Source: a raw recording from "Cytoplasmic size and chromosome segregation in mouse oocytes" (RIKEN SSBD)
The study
The authors artificially halve or double the cytoplasm of mouse oocytes, film controls alongside, and ask whether cytoplasmic volume matters for the acentrosomal spindle and for chromosome segregation in meiosis I.

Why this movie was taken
It is one of many recordings of single live oocytes made to compare cytoplasmic sizes. The file name points to Figure 1C, but whether this oocyte is halved, doubled or control was not recorded, and the meaning of "L45" is unknown. Left panel: confocal fluorescence, maximum projection of 11 planes 4 µm apart, so depth is lost. Markers are not named in the archive; green (EGFP) is probably spindle microtubules and magenta (mCherry) probably chromosomes, both inferred. Right panel: transmitted light, middle plane only. 0.119 µm per pixel, field 53 µm, so the whole cell may not fit. 200 frames about 5.03 min apart, 0 to 1000 min; the stage at time 0 is not recorded. 22 frames are missing and black. Whole-field jumps are probably microscope re-centring. Images are smoothed, gamma 0.8, with fixed contrast per channel; a weak channel can show mostly background, and bleaching is uncorrected. The recording was not chosen for what it shows and may be uneventful.

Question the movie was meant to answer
How do the spindle and chromosomes behave over time in this oocyte, for comparison between oocytes of different cytoplasmic size?

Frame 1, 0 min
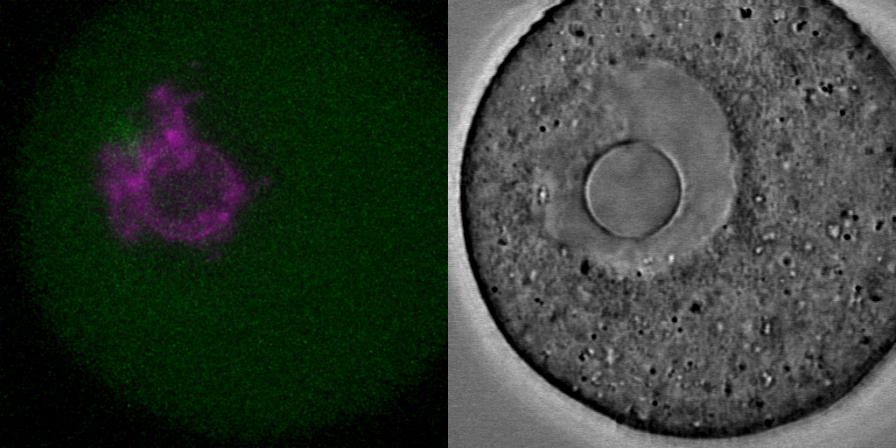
This is a mouse oocyte in meiosis I. A fully grown oocyte waits in prophase with its chromosomes in a large nucleus, the germinal vesicle. On resumption, Cdk1–cyclin B rises and the envelope breaks down. Lacking centrosomes, the cell gathers microtubule-organising centres and, with chromatin-driven nucleation, builds a spindle that becomes bipolar over hours. It aligns paired homologues, moves to the cortex and sheds one set into a small polar body. Changing cytoplasmic volume tests whether the supply and dilution of cytoplasmic factors affects spindle assembly and segregation accuracy.

Here the oocyte is still at, or just leaving, the germinal vesicle stage: a granule-free nucleus about 23 µm wide encloses an intact nucleolus of about 11 µm. The probable chromatin marker rims the nucleolus and extends outward in clumps, the surrounded-nucleolus arrangement known from fully grown, largely transcriptionally silent oocytes. The probable microtubule marker is mostly diffuse, with no spindle; a faint patch lies where the nuclear border is indented and blurred, perhaps an organising centre pressing on an envelope close to breakdown. The cell's curvature suggests a diameter near 57 µm, small for a mouse oocyte and compatible with halving, but not proof of it.

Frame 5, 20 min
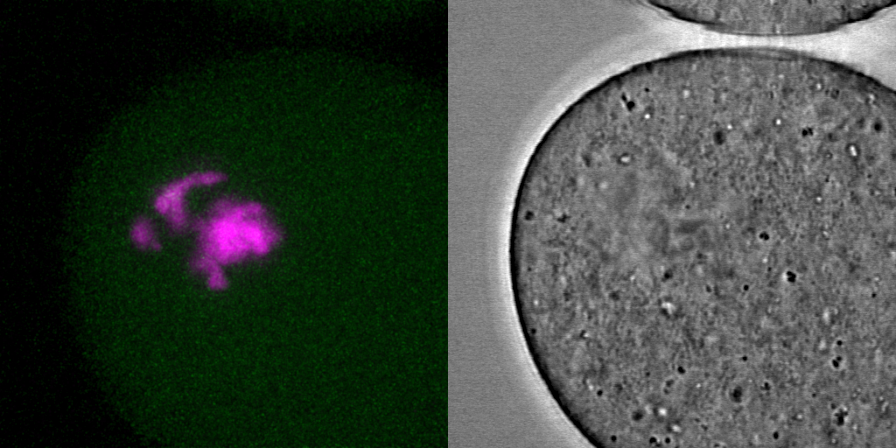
The oocyte undergoes germinal vesicle breakdown, committing it to meiosis I. At 5 min the nucleus and nucleolus still stand. By 10 min the nuclear border and nucleolus are gone, leaving a ragged clear area that granular cytoplasm largely fills over the next 10 min. Cdk1 activity, known to disassemble lamina, pores and nucleolus, probably drives this abrupt step, so nuclear and cytoplasmic contents now mix.

Freed from the nucleolar rim, the chromatin gathers into a main mass with outlying clumps and a curved strand, and its signal strengthens. This fits condensation into bivalents, though a shift in depth could add to the brightness. Individual bivalents are not resolved.

The faint probable microtubule patch persists at 5 min beside the chromatin, supporting an organising centre at the nuclear indentation, then becomes undetectable. It may have dispersed or left the imaged depth. No spindle is visible yet, as expected so soon after breakdown.

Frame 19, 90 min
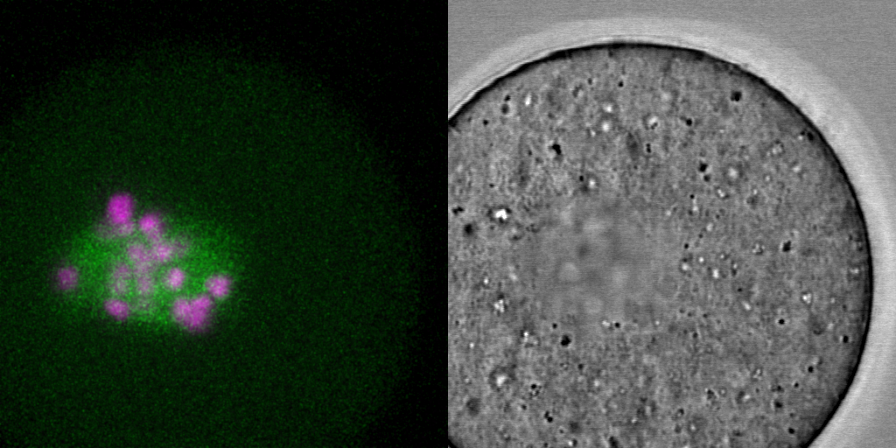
The oocyte now builds its meiosis I spindle and spreads its condensed chromosomes through it. At 30 min the chromatin is still clumped, with only faint strands of the probable microtubule marker nearby. By 55 min a dense microtubule mass about 25 µm long surrounds separate compact bodies, probably bivalents, though overlap prevents counting all 20 expected. In other mouse oocytes, organising centres and chromatin-driven Ran-GTP signalling promote this nucleation; that probably explains why microtubules concentrate here.

The mass then becomes shorter and broader, although rotation could contribute. Organelles are excluded from it, leaving a granule-free zone in transmitted light. Several chromosomes sit at its edge and others appear inside, perhaps on its near or far surface. This resembles early prometaphase, when chromosomes are known to be pushed outward over a microtubule ball; neither clear poles nor a metaphase plate is visible. The assembly also lies nearer the cell centre than the original nucleus, suggesting some centring.

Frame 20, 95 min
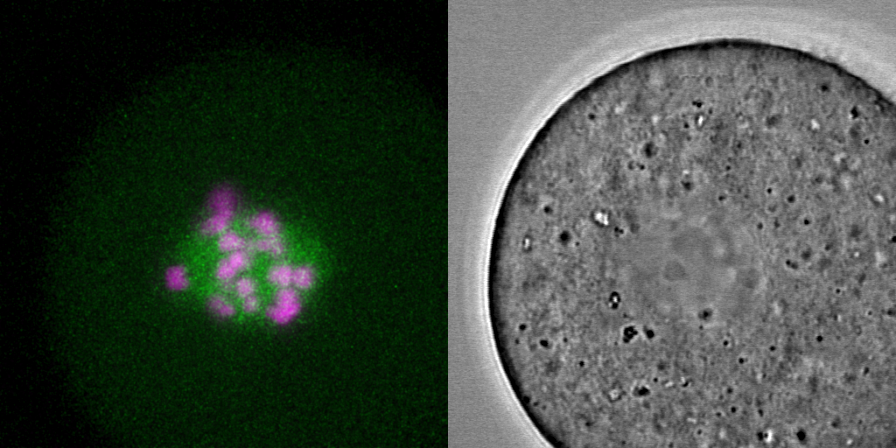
The chromosomes remain in prometaphase, rearranging locally over the microtubule mass without congressing to a plate. The whole cell shifts with the field, so only relative movements count. Once this shift is removed, most outer chromosomes keep their places, while a cluster and its neighbour on one flank lie about 1–2 µm closer to the rest, and the microtubule mass looks slightly more compact. Kinetochore–microtubule attachments and motors on the chromosome arms probably drive such movements, though a small rotation could look the same.

Several interior chromosomes now appear brighter and more distinct. Because the organelles seen in transmitted light also differ, a focus change probably contributes, so this is not good evidence for further condensation. One chromosome still sits isolated at the mass's edge, about where it was before. No bipolar axis is evident, and the assembly's offset of about 4–5 µm from the estimated cell centre is essentially unchanged, so centring has not visibly advanced.

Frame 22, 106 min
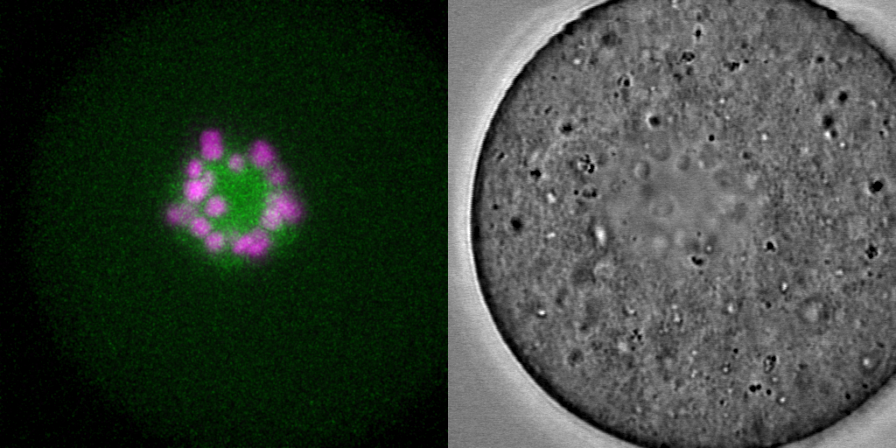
The oocyte has arranged its chromosomes as a ring around the microtubule mass, resembling the prometaphase belt known from other mouse oocytes. There, chromosomes slide over the microtubule ball to the equator as it becomes bipolar, helped by arm-bound motors such as Kid, before stable biorientation. Here the chromosomes scattered across the middle at 95 min have left it by 101 min, when a ring about 16 µm wide surrounds a microtubule-filled core. Because the projection adds up many planes, the nearly empty core suggests that both the near and far surfaces have cleared, though a belt turning to face the viewer would look similar, and the oocyte may have rotated with the shift.

By 106 min the ring persists, about 95 min after nuclear breakdown. The formerly isolated chromosome now touches its neighbours, while one body remains inside the ring. If this is a belt, its axis points toward the viewer, so poles would be hidden and bipolarity remains unproven.

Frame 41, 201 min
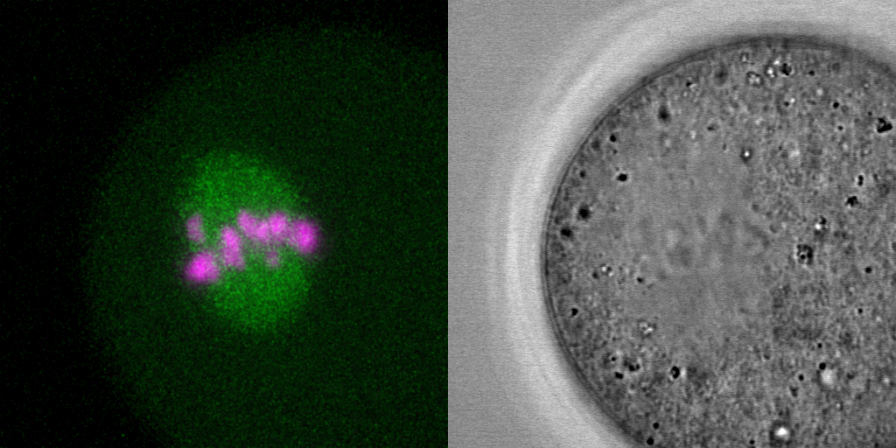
The oocyte turns its compact microtubule ball into an elongated bipolar spindle and gathers its chromosomes toward the equator. The ring seen at 106 min persists as an outer rim until about 141 min, widening slightly from about 14 to 16 µm while a few more chromosomes appear inside it. From 156 to 176 min it keeps that length but narrows from about 14 to 10 µm, as a belt does when it turns from face-on toward edge-on. This supports a real, though loose, prometaphase belt, which in other mouse oocytes forms around the future equator as kinesin-5 (KIF11) sorts microtubules within the spherical spindle (PMC12457643). By 171 min microtubules extend beyond both sides of the tilted chromosome array. By 201 min, about 190 min after nuclear breakdown, a broad-ended barrel roughly 22 µm long carries chromosomes across its middle. KIF11 sliding probably drives this elongation, although some of it may be the axis turning into view.

The irregular band, with chromosomes still several micrometres apart along the axis, indicates late prometaphase rather than tight metaphase.

The assembly's offset from the estimated cell centre grows from 4 to about 12 µm by 171–185 min, reversing the earlier centring, then eases to 9–10 µm. Its axis lies oblique to the nearest cortex, nearer parallel than pole-first, so this is not clearly pole-first migration; cell rotation could contribute.

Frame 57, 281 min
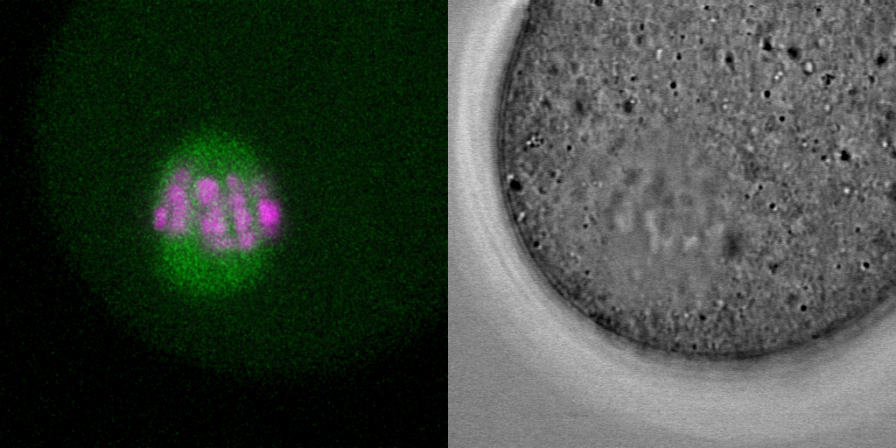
The oocyte tightens its chromosomes into a metaphase-like plate, then probably tilts the spindle instead of segregating them. By 241 min, about 230 min after nuclear breakdown, the chromosomes form a straight band about 15 µm wide across a barrel roughly 21 µm long. This suggests that most bivalents have reached the equator, probably as kinetochores gain more stable attachments to both poles.

The chromosomes then fan out, filling a broad disc by 266 min while the spindle outline becomes rounder. Many chromosomes enter the single transmitted-light plane together, favouring a plate turned toward the viewer, though partial loss of alignment is possible. At 276 min a compact band is back across the barrel, which shows the fanning was reversible; by 281 min it begins to widen again. Several chromosome strands run along the axis, consistent with bivalents under tension or with neighbours overlapping in a tilted plate. No separating sets are visible.

The spindle first drifts inward, its offset falling from about 10 to 7 µm by 236–241 min, then moves out to about 12 µm by 276–281 min. Over the same time its axis turns from nearly parallel to the nearest cortex to about 35° from pointing at it, with one pole roughly 7 µm away. This suggests early pole-first migration, known from other mouse oocytes to depend on actin, but rotation could contribute.

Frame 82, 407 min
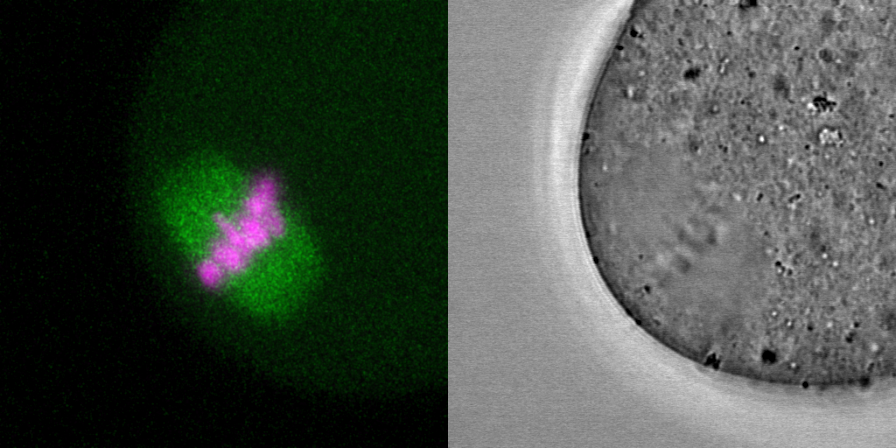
The oocyte holds its bivalents in metaphase and, late in the interval, places the whole spindle near the cortex without segregating them. At 302 min the plate faces the viewer, with about 17–20 separable bodies spread over a microtubule-filled disc, close to the 20 bivalents expected. As the plate turns to face the viewer between 281 and 291 min the organelles keep nearly the same arrangement, so the spindle itself tilts inside the oocyte; this supports the earlier reading that alignment was not lost. The spindle then swings back, and by 407 min a band about 14 µm wide and 5–6 µm thick crosses a broad-ended barrel about 22 µm long; one body still protrudes poleward.

The projected offset is about 14–15 µm at 296–322 min, falls to 11–12 µm by 337–372 min even though the axis then points toward the nearest cortex, and jumps to 15–16 µm at 377–382 min, where it stays. The jump comes within 5–10 min, together with a swing of the axis, so rotation carrying the spindle into side view could explain it as well as actin-driven migration. At 407 min the axis lies nearly parallel to the cortex, with one end of the plate about 4 µm from it, so a pole-first approach was not sustained. About 395–400 min after nuclear breakdown, anaphase has not begun, compatible with checkpoint restraint of APC/C, which the movie does not test.

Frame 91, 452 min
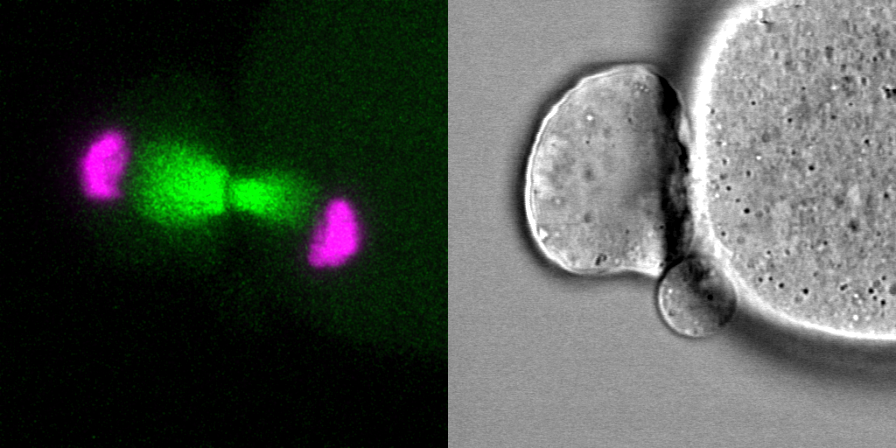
The oocyte completes anaphase I and extrudes its first polar body. The metaphase plate of 407 min is split by 417 min, about 400–410 min after nuclear breakdown, into two ragged sets whose centres are about 9 µm apart inside a barrel still lying along the cortex. A few chromosomes trail toward the gap at 417 min, but by 422 min the sets are about 18 µm apart and nothing lags between them, so the stragglers caught up. This abrupt split fits APC/C activation and separase cutting arm cohesin. Near the spindle the cell outline is already flattened at 417 min.

At 422 min the spindle is still roughly parallel to the cortex while two blurred protrusions bulge beside it. By 427 min the midzone microtubules brighten sharply and the spindle bends, and by 432–437 min one set lies in a protrusion that becomes the polar body, so spindle rotation probably accompanies extrusion. In mouse oocytes paired protrusions over a parallel spindle, one later filled as the spindle rotates, are known from anaphase II (PMC8448345), and actin-driven protrusion begins after anaphase onset in meiosis I (PMC6168559). From 437 min a waist pinches the midzone, probably by actomyosin ring constriction. By 452 min a dark gap at the cell–polar body boundary resembles a midbody.

The sets compact into dense masses nearly 29 µm apart, though tilt hides some earlier distance. The polar body, about 19 by 25 µm, is large for this oocyte; a 9 µm neighbour without detectable chromatin probably comes from the second protrusion, which received no chromosomes.

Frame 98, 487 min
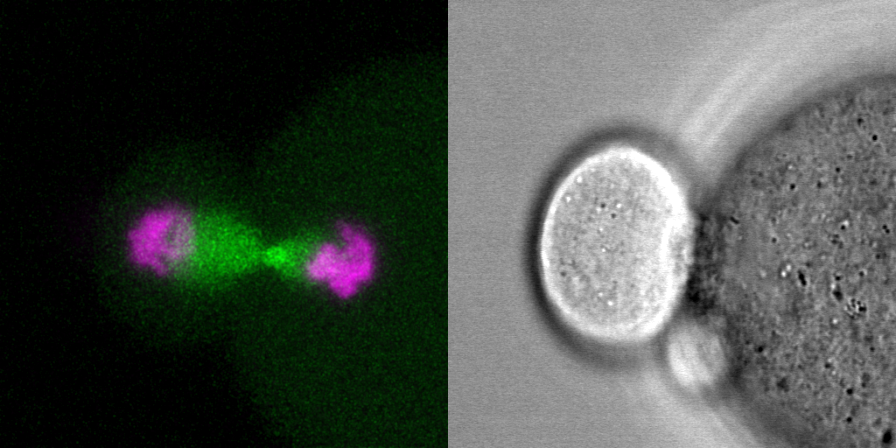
The oocyte moves through telophase I, tightening the bridge to its first polar body and relaxing the two chromosome sets. By 472 min the remaining midzone microtubules taper to a narrow neck with a bright bead at the cell–polar body boundary, replacing the earlier dark gap. This fits a midbody in which ring constriction bundles microtubules. Signal still spans the neck, so abscission is not shown, and the dimmer flanking arrays suggest midzone disassembly, though bleaching may add.

The compact chromosome bars become broader, ragged clusters, while their projected separation falls from about 29 to 21 µm, mostly between 457 and 472 min, then holds. Tilt could explain both, especially as focus also shifts; real loosening and recoil toward the boundary as the spindle shortens are possible too. No nuclei form, and mouse oocytes normally enter meiosis II without them; no second spindle is visible yet.

The polar body rounds from a flat-sided shape to a smooth oval, probably as its cortex regains even tension, and the small cytoplasmic fragment persists.

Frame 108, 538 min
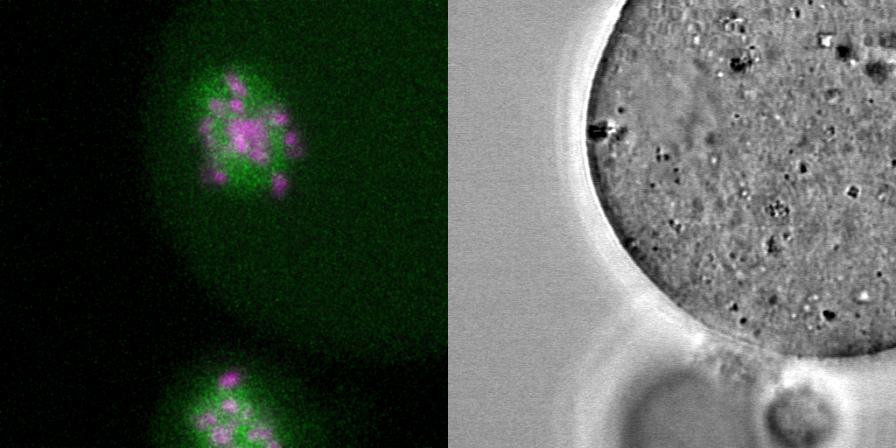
The oocyte enters meiosis II without forming a nucleus, dismantling its telophase microtubules and starting a second spindle. The midbody bead is gone by 497 min, when the oocyte's half-array already narrows to a thin point and the microtubule link across the neck has dropped to a faint trace. By 513 min no microtubules visibly link the two sets, although membrane abscission is not shown.

The chromosome clusters then break into separate bodies, probably dyads, spread over a microtubule ball by 523 min; this supports real loosening in the previous interval. At 538 min the oocyte's mass is about 13 by 15 µm, with outlying chromosomes and no plate or clear poles, resembling prometaphase II. Rebounding Cdk1 and Mos–MAPK activity, known from other oocytes, probably keeps chromosomes condensed and drives assembly. The polar body's chromosomes also disperse among microtubules, so its large cytoplasm probably retains similar activity.

The sets move from about 21 to at least 34 µm apart between 513 and 538 min, as polar body and spindle shift relative to each other along the oocyte's periphery; part of the polar body's set lies outside the field by then. Losing the microtubule link may permit this, but rotation could contribute.

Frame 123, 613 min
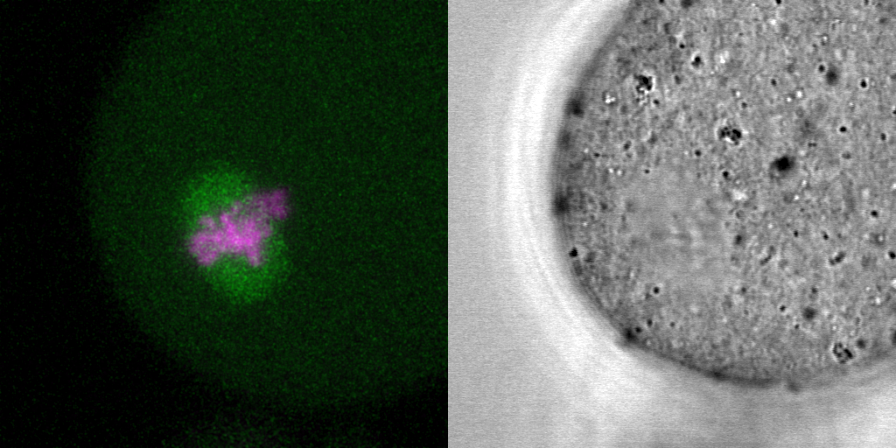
The oocyte organises its second meiotic spindle, gathering the chromosomes scattered at 538 min into a broad band between two microtubule-rich ends. By 543 min, about 125 min after anaphase I and only some 30 min after the sets lose their visible microtubule link, microtubules already flank the chromosomes on two sides, in keeping with the rapid (under 1 h) assembly known for mouse meiosis II spindles (PMC7253481). The array looks less ordered at 563–578 min, perhaps because it is tilted. By 588 min, about 170 min after anaphase I, a bipolar barrel is clear; it persists through changes of tilt and is about 17 µm long at 613 min, shorter than the 21–23 µm of meiosis I. Motor-driven pole separation and sister-kinetochore attachment to opposite poles probably produce this order. The band remains ragged, about 13 by 7 µm with one protruding group, so late prometaphase or an imperfect metaphase II fits; tilt may add thickness.

The axis lies roughly parallel to the nearest cortex at 613 min, as is usual at metaphase II. The projected offset dips from about 11–12 to 9 µm at 588–603 min and is back near 11 µm at 613 min, so there is no lasting inward movement.

At 553 and 563 min, the polar body still holds separate chromosomes over microtubules without a plate. It then lies mostly outside the field, so its later fate is unknown.

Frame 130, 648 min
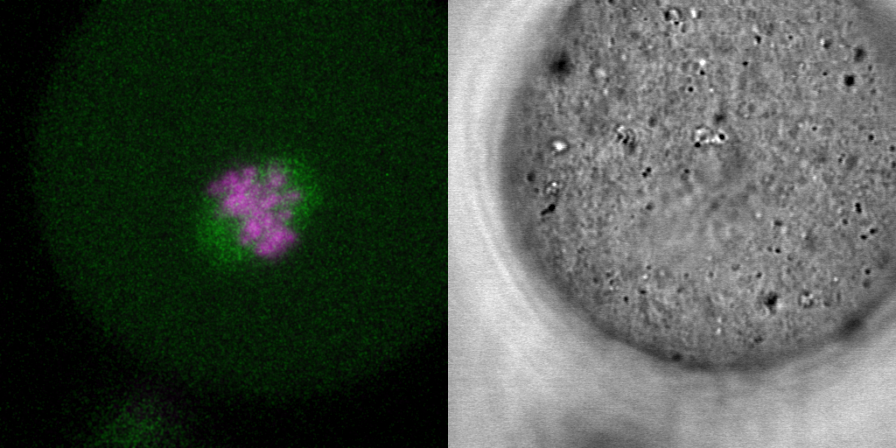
The oocyte keeps its dyads on the second meiotic spindle without segregating them, while the spindle swings through a large angle. When seen edge-on at 633 and 643 min, the chromosomes form a band about 6–7 µm thick, about as tight as before. The barrel stays about 16–17 µm long. An outlying chromosome group at the plate's edge stays distinct until 638 min, then cannot be told apart; it may have joined the plate or be hidden behind it. About 230 min after anaphase I, this suits metaphase II, which mouse oocytes hold through Emi2 inhibition of APC/C, though the arrest itself is not tested here.

The axis barely turns until 633 min, then swings by roughly 100° in projection by 648 min, fastest between 638 and 643 min. The spindle's projected offset falls from about 11–12 to 6 µm as it moves some 40° around the projected cell centre, while the partly visible polar body shifts only slightly and the opposite way. Simple rotation of the oocyte and polar body together in the viewing plane therefore does not explain the swing. Rotation out of that plane may carry the spindle toward the near or far surface, or the spindle may move within the cell, so true inward migration is not shown.

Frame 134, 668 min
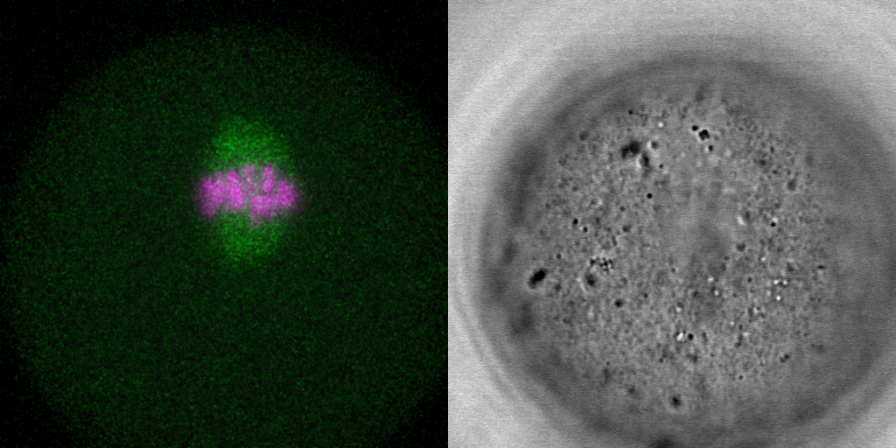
The oocyte holds its dyads in a metaphase II-like state while the spindle finishes its swing and settles with the plate nearly edge-on. The broad, irregular chromosome array of 648 min becomes an arched band by 653 min and a straighter one by 668 min, about 12 µm across and 6–7 µm thick. Recovery of the band as the axis comes into view suggests that the earlier spread was largely tilt, not lost alignment. One small poleward protrusion remains at 663 and 668 min, but no sets separate about 250 min after anaphase I, as expected if Emi2 restrains APC/C.

The axis turns by roughly 60–70° in projection by 663 min, then shifts back only about 10°. The barrel appears about 18 µm long, slightly longer than before, which tilt alone could explain. The spindle passes across the projected cell centre: its offset falls from about 6 to 2 µm at 653 min, then grows to about 8 µm on the opposite side by 668 min. A peripheral spindle crossing the near or far face of a turning oocyte would look like this, and the blurred cell edge fits a focal plane following it away from the equator. The organelle pattern also changes between 648 and 653 min, so out-of-plane cell rotation probably contributes; a spindle moving through the cell's middle cannot be excluded.

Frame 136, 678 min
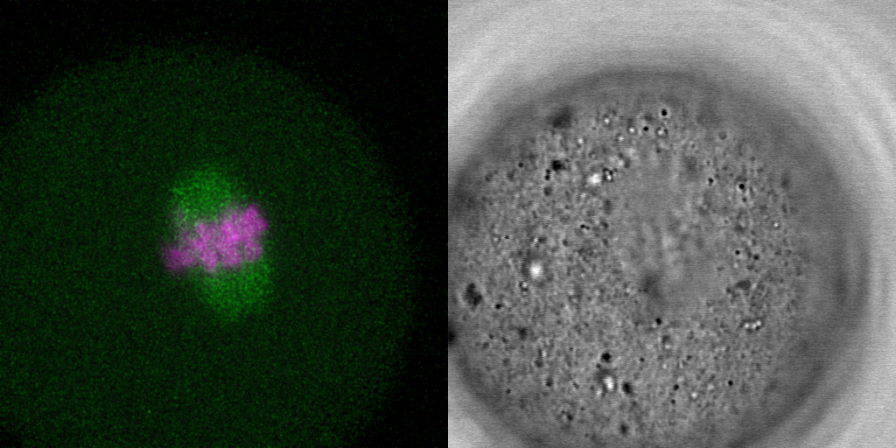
The oocyte keeps its dyads in a metaphase II-like state while the spindle reorients again. The axis barely moves until 673 min, then plate and poles turn together by roughly 15–20° in projection by 678 min, so the barrel rotates as a unit. This coherence probably reflects stable microtubule attachments holding the chromosomes to both poles.

Between 673 and 678 min, several recognisable organelles shift with the field but keep nearly the same arrangement. Whole-cell rotation in the viewing plane therefore explains little of this turn, unlike the earlier large swing. Cytoplasmic flow or actin forces might turn the spindle, although slight tilting out of plane remains possible.

The chromosome band remains about 7 µm thick and now spans about 13 µm, with a small group protruding at one edge. The barrel appears 18–19 µm long; tilt could explain these modest differences. No sets separate about 260 min after anaphase I, and the spindle does not visibly approach the cortex.

